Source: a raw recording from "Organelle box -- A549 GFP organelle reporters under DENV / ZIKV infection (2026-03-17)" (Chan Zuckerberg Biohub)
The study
Live A549 human lung adenocarcinoma cells, each well carrying one GFP-tagged organelle marker, were imaged in 3D on a spinning-disk confocal, either uninfected or after dengue or Zika virus was added. The collection pairs organelle reporters with label-free phase; nobody chose this field for what it shows, and it may be uneventful.

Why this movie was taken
It is one of 9 fields from dengue well C4 with this marker; 17 uninfected fields (wells A4, B4) share its layout and contrast. Left: GFP-tagged SLC3A2, a plasma membrane marker, as a maximum projection that may not span the whole cell depth (gamma 0.7; brightest parts can saturate). Right: label-free phase, one plane. 0.353 µm per pixel. Five frames, at 0, 6, 12, 18 and 24 h after the first; filming began a few hours after virus was added, dose not given. No channel reports which cells are infected. Cells can move, divide or detach unseen between frames. Bleaching, drift and focus are uncorrected. Fields of one well may overlap and are not independent replicates.

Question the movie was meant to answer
Over 24 h in a dengue-exposed well, do the membrane marker, cell shape, cell number or phase appearance change, and if so when and in which cells?

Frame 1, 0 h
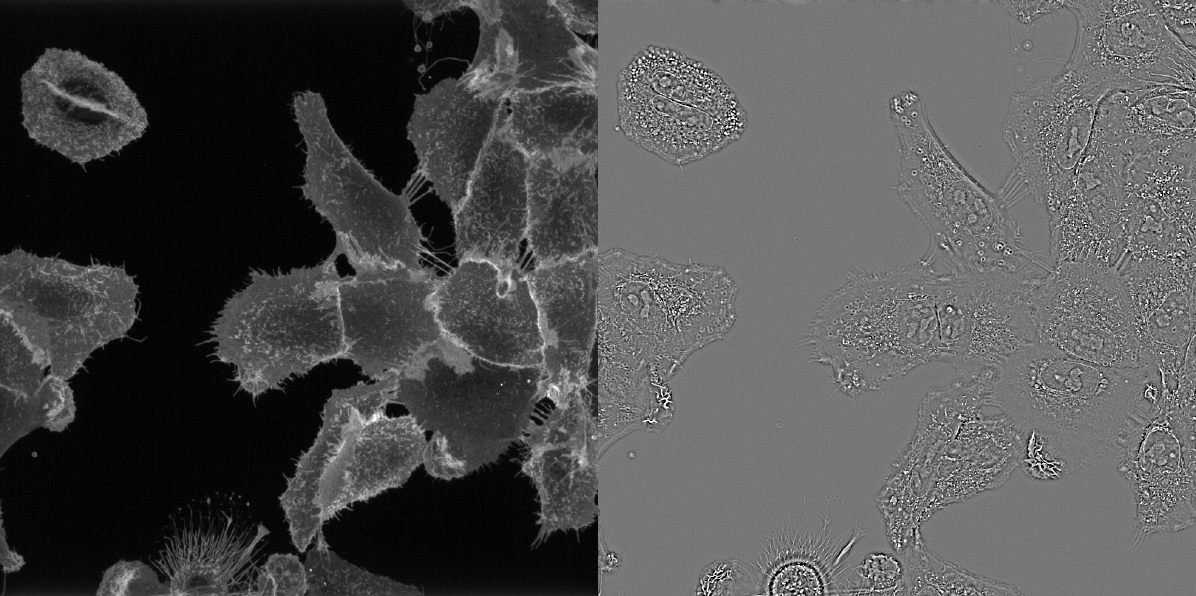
SLC3A2 (CD98hc) is a single-pass glycoprotein that escorts amino acid transporters such as LAT1 to the cell surface and also associates with β1 integrins, so its GFP tag outlines the plasma membrane of these A549 epithelial cells. Dengue virus enters by endocytosis, replicates on ER membranes and leaves through the secretory pathway. Infection could therefore alter surface protein traffic, adhesion or survival without marking the membrane directly, and the movie asks whether any of this shows over a day.

At the start the cells are mostly well spread and attached, in a loose island with open substrate around it. Contacts appear as bright seams, where two membranes lie together or overlap, and thin strands, probably retraction fibres or filopodia, bridge the gaps. Short bright ridges on many upper surfaces are probably microvilli; one smoother, dimmer cell has few, so surface texture and marker level already vary. The isolated pair split by a straight seam is probably two recent daughters, and refractile granules, perhaps vesicles or lipid droplets, already crowd its rim. Near the bottom, a round cell holds the substrate by radial retraction fibres, which fits mitotic rounding, although early detachment is possible. Crumpled, refractile knobs with folded SLC3A2-labelled membrane sit beside it and at the margins of a few other cells; they could be collapsed retracting edges or remnants of dying cells, so some damage may precede the movie. Nothing here tells which cells are infected.

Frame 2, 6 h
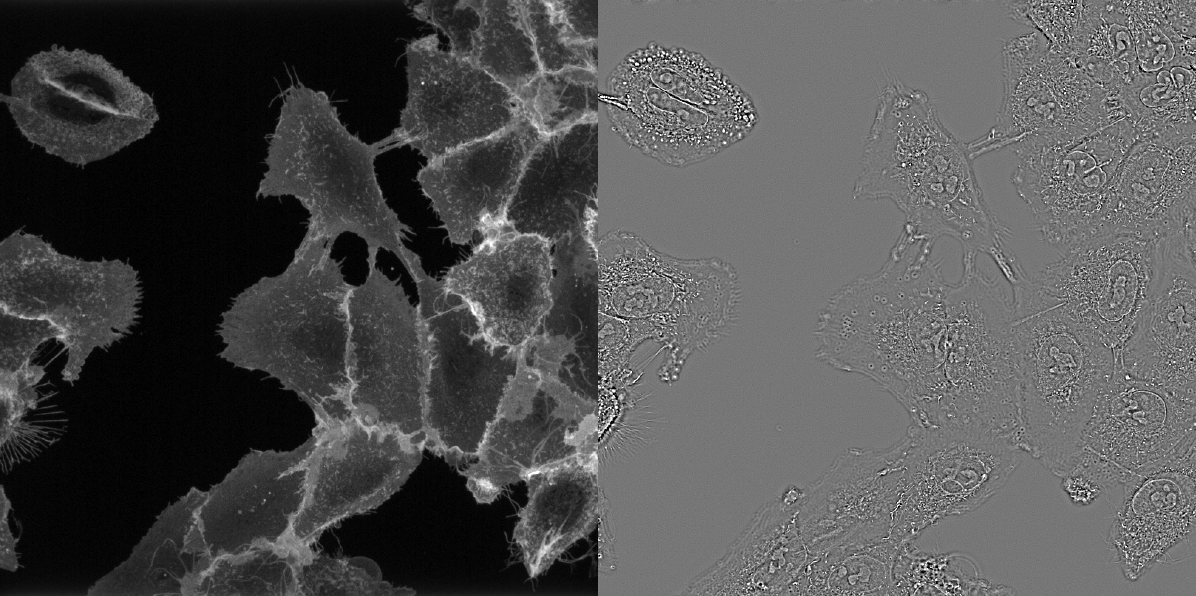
The cells are still moving and adjusting their contacts, with no widespread sign of injury. The spindle-shaped cell above the central pair has broadened into a triangle and now holds its neighbours by thick membrane tethers, probably drawn out as adherent cells pulled apart. The central pair below it keeps its seam while both cells lengthen. Their upper surfaces carry sparser ridges, plausibly because spreading uses up membrane folds, whereas one cell to their right stays densely ridged.

The round cell at the bottom is gone and spread cells occupy that area. This fits completed mitosis, but detachment or migration cannot be excluded across a six-hour gap. Another cell has rounded on retraction fibres at the left edge, again probably mitotic. The isolated pair remains joined, its rim still granular, and a process from a cell outside the field now reaches it.

SLC3A2 still outlines the cell surfaces, without obvious relocation inside. Most nuclei and nucleoli look intact in phase. The exception is a vesicle-rich cell at the bottom edge, which carries a pale, membrane-bounded balloon about 14 µm across. This is probably a large bleb and suggests local injury, but it cannot be assigned to dengue.

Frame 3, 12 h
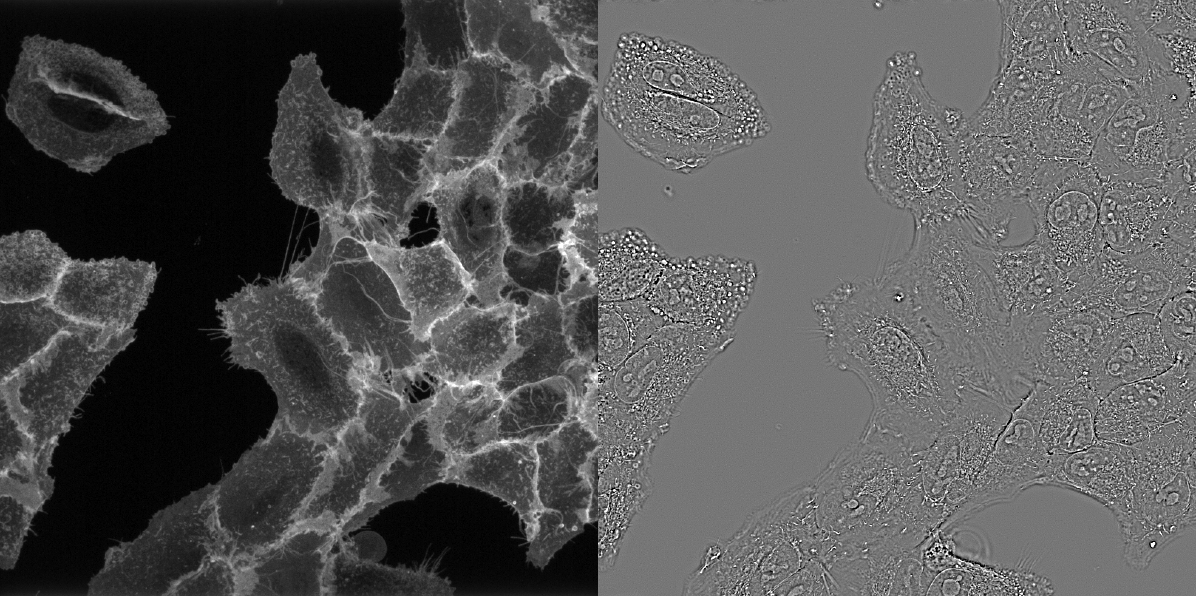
The epithelial island is becoming denser rather than falling apart. More, smaller cells now fill its right side, and the gap beside the triangular cell has largely closed into shared seams. Division and migration probably both contribute, but no division was caught. At the left edge, spread, tightly joined cells occupy the place of the rounded one, consistent with completed mitosis.

The central pair apparently persists: its left cell has narrowed and carries denser ridges, while the right stays smooth, which supports the idea that spreading draws on membrane folds. Bright margins and strands crossing smooth cells suggest neighbours overlapping them. Dim ovals over some nuclei probably mean the projection misses their tops, not that SLC3A2 is lost.

The clearest internal change is in the left-hand group. Two compact, ridged cells now form its upper edge, where one spread cell dominated before, and refractile granules crowd their rims; granules there are about seven times denser than at 6 h. They resemble those that the isolated pair still carries. The scalloped SLC3A2 margin suggests that some are small surface blebs rather than internal vesicles. The balloon on the bottom-edge cell persists and stands clearer of the cell body, so it is a lasting local defect rather than a brief bleb. Most nuclei look intact, and nothing ties these changes to dengue.

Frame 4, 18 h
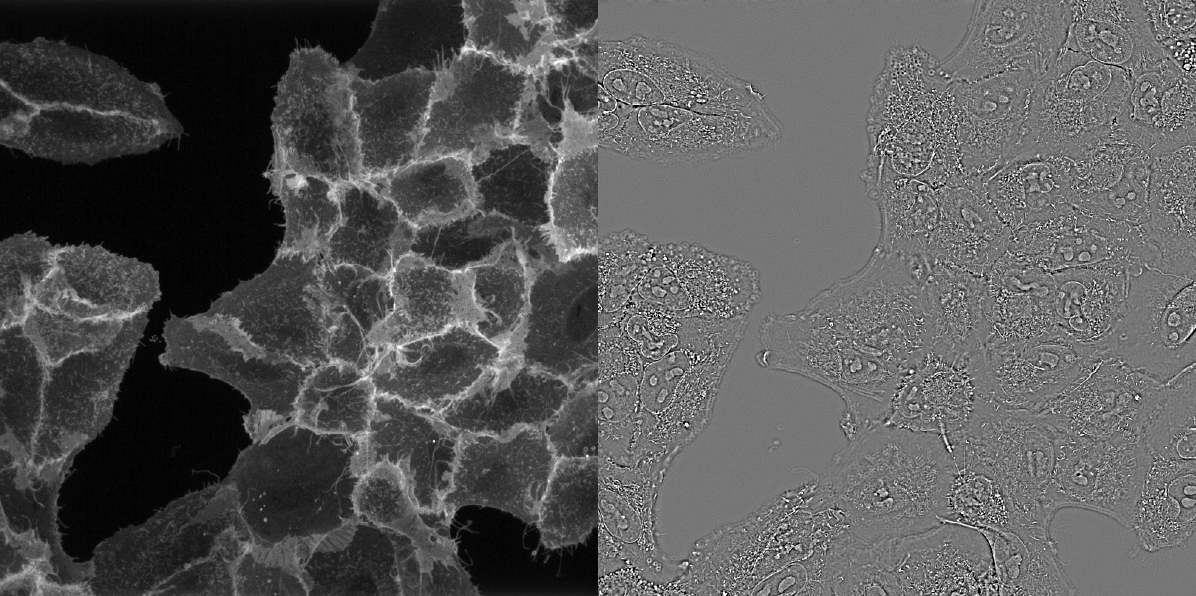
The epithelium continues to knit itself together, with no spreading loss of cells. The small holes at the island's centre have sealed and the bay beneath it is narrower, while an edge cell pushes a broad protrusion toward the left-hand group. Many seams have widened into bright sheets, probably lamellae sliding over neighbours and doubling the membrane. Curled strands on some surfaces are probably filopodia or retraction fibres left as cells shift. The central pair can no longer be followed with confidence.

The isolated pair has spread and flattened. Its seam now forks around a third cell at the field edge, more likely a newcomer than a daughter, because a process from outside had reached the pair by 6 h. Its refractile granules fall to about a third of their earlier density, and those of the left-hand group to about half. The loss accompanies spreading in the pair, which argues against steadily worsening vacuolation and suggests that granularity partly reflects how compact a cell is. The balloon at the bottom edge is gone, but its cell's fate is unclear. Two compact, granular cells lower in the island, joined by a thin strand, could be recent daughters or stressed.

SLC3A2 remains at the surface, dimmer on broad, smooth cells, plausibly because they are flatter. Nothing here distinguishes infected cells.

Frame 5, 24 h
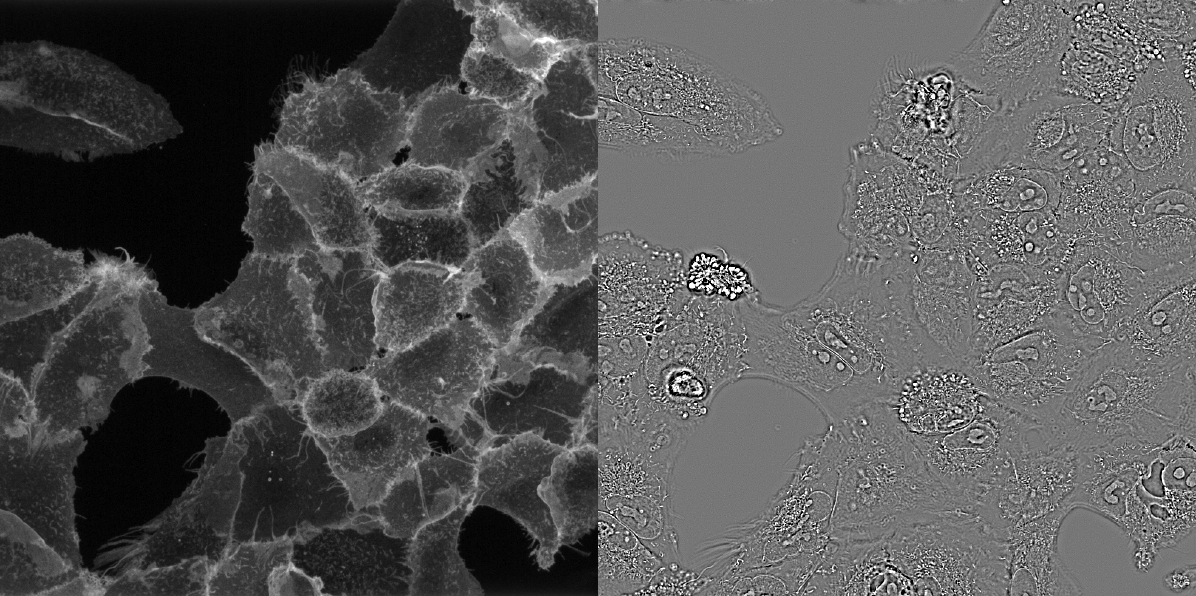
Death or severe injury now seems likely in a few cells, even as the epithelium keeps joining up. The edge cell's protrusion has reached the left-hand group, enclosing much of the former bay within a bridge of membrane. Meanwhile, compact, high-contrast clumps have appeared in phase at the island's upper edge, on the left-hand group and at the bottom, larger and more refractile than the knobs seen earlier. They resemble apoptotic remnants lying on, or perhaps engulfed by, living neighbours. SLC3A2 is locally brighter at each: a tuft of membrane processes surrounds the one atop the left-hand group, a membrane collar marks the bottom one, and the ring-shaped body coincides with a bright patch. Neighbouring cells may therefore be wrapping them, or the remnants may keep folded membrane of their own.

One of the two compact, granular cells has rounded up with dense microvilli; without visible chromosomes, mitotic entry and stress remain open. Many overlapping sheets have narrowed and small holes have reopened at cell corners, probably from contraction or cell rearrangement. One dim cell shows clustered SLC3A2 puncta, perhaps endosomes or microvillar tips.

Surface labelling persists but is about 10% dimmer on average than at 18 h. Fewer overlaps and flatter cells may contribute, as may reduced synthesis. The clumps are scattered, and nothing identifies their cells as infected.

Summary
SLC3A2 travels to the cell surface with its transporter partners, so its GFP tag traces how A549 membranes spread, fold and meet. At 0 h the cells formed a loose island, with ridged surfaces and strands bridging the gaps. A round cell on retraction fibres at 0 h, and another at 6 h, were replaced by spread cells in later frames; completed mitosis is likely but was not caught. By 12 h more, smaller cells packed the island, and gaps had become shared seams. Cells covered about half the field at 0 h and three quarters by 18 h, then hardly more. At 18 h central holes had closed and many seams were broad sheets, probably overlapping lamellae. By 24 h the island had joined the left-hand group, although small corner holes had reopened and one granular cell had rounded. Large refractile clumps, probably dying cells or remnants, then lay among healthy-looking neighbours. Smaller refractile bodies were already present at 0 and 6 h, and one cell carried a balloon-like bleb at 6 and 12 h. The layer gained cover despite probable scattered death.

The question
Partly. SLC3A2 stays at the surface in all five frames, with no general relocation; puncta in one dim cell at 24 h are ambiguous. Its mean brightness falls about 16% between 12 and 24 h. From 18 to 24 h it fell 6–10% in all three dengue-well fields compared, while it rose 7–10% in three uninfected fields from two wells. Dengue can repress host translation (PMC5225315), but the dengue well was already dimmer at 0 h, and crowding, flattening or well position could contribute. Cells become more crowded, mainly by 12 h, through probable division plus migration across the field edge. Shapes change continually as contacts form. Phase appearance changes most at 24 h. Strongly refractile material then covers about 4–5% of the cell area in the dengue-well fields and 1–2% in the uninfected ones. Uninfected fields nevertheless contain similar clumps, granular cells and rounded cells, and at some earlier times as much refractile material as 3%. A late rise in damage in the dengue well is therefore suggested, not established: it is one well, and infected cells are unidentified. In other A549 work dengue-induced death became prominent only around 48 h (PMC3817122), so scattered death here would be early.

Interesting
1. At 24 h a refractile body sits in a ring within the left-hand group, over a patch of brighter SLC3A2. A living cell may have engulfed a dying neighbour (efferocytosis) or a live one (entosis). Low confidence: it could lie on top. Three-dimensional membrane imaging every few minutes, with a death dye and a lysosomal marker, would distinguish these.

2. Refractile granules crowd the rim of the isolated pair from 0 to 12 h, and of the upper left-hand cells at 12 h, then thin out by 18 h while the cells survive. They could be lipid droplets, lamellar bodies, swollen endosomes or small surface blebs, and in the pair they fade as the cells spread. Granular cells also occur in uninfected fields, so the granules need not be viral. Good confidence in the fading, low in identity. Neutral-lipid and LAMP1 labels, followed by dengue antigen staining of the same cells, would test it.

3. Smooth, spread cells, including the bridge cell at 24 h, look dimmer than compact, ridged ones, and the isolated pair loses more than half its brightness as it flattens over the day. Spreading may unfold microvilli and thin the projected membrane, or expression may differ. Moderate confidence in the association, low in the cause. A second membrane label and full-depth integrated signal would separate geometry from SLC3A2 abundance.

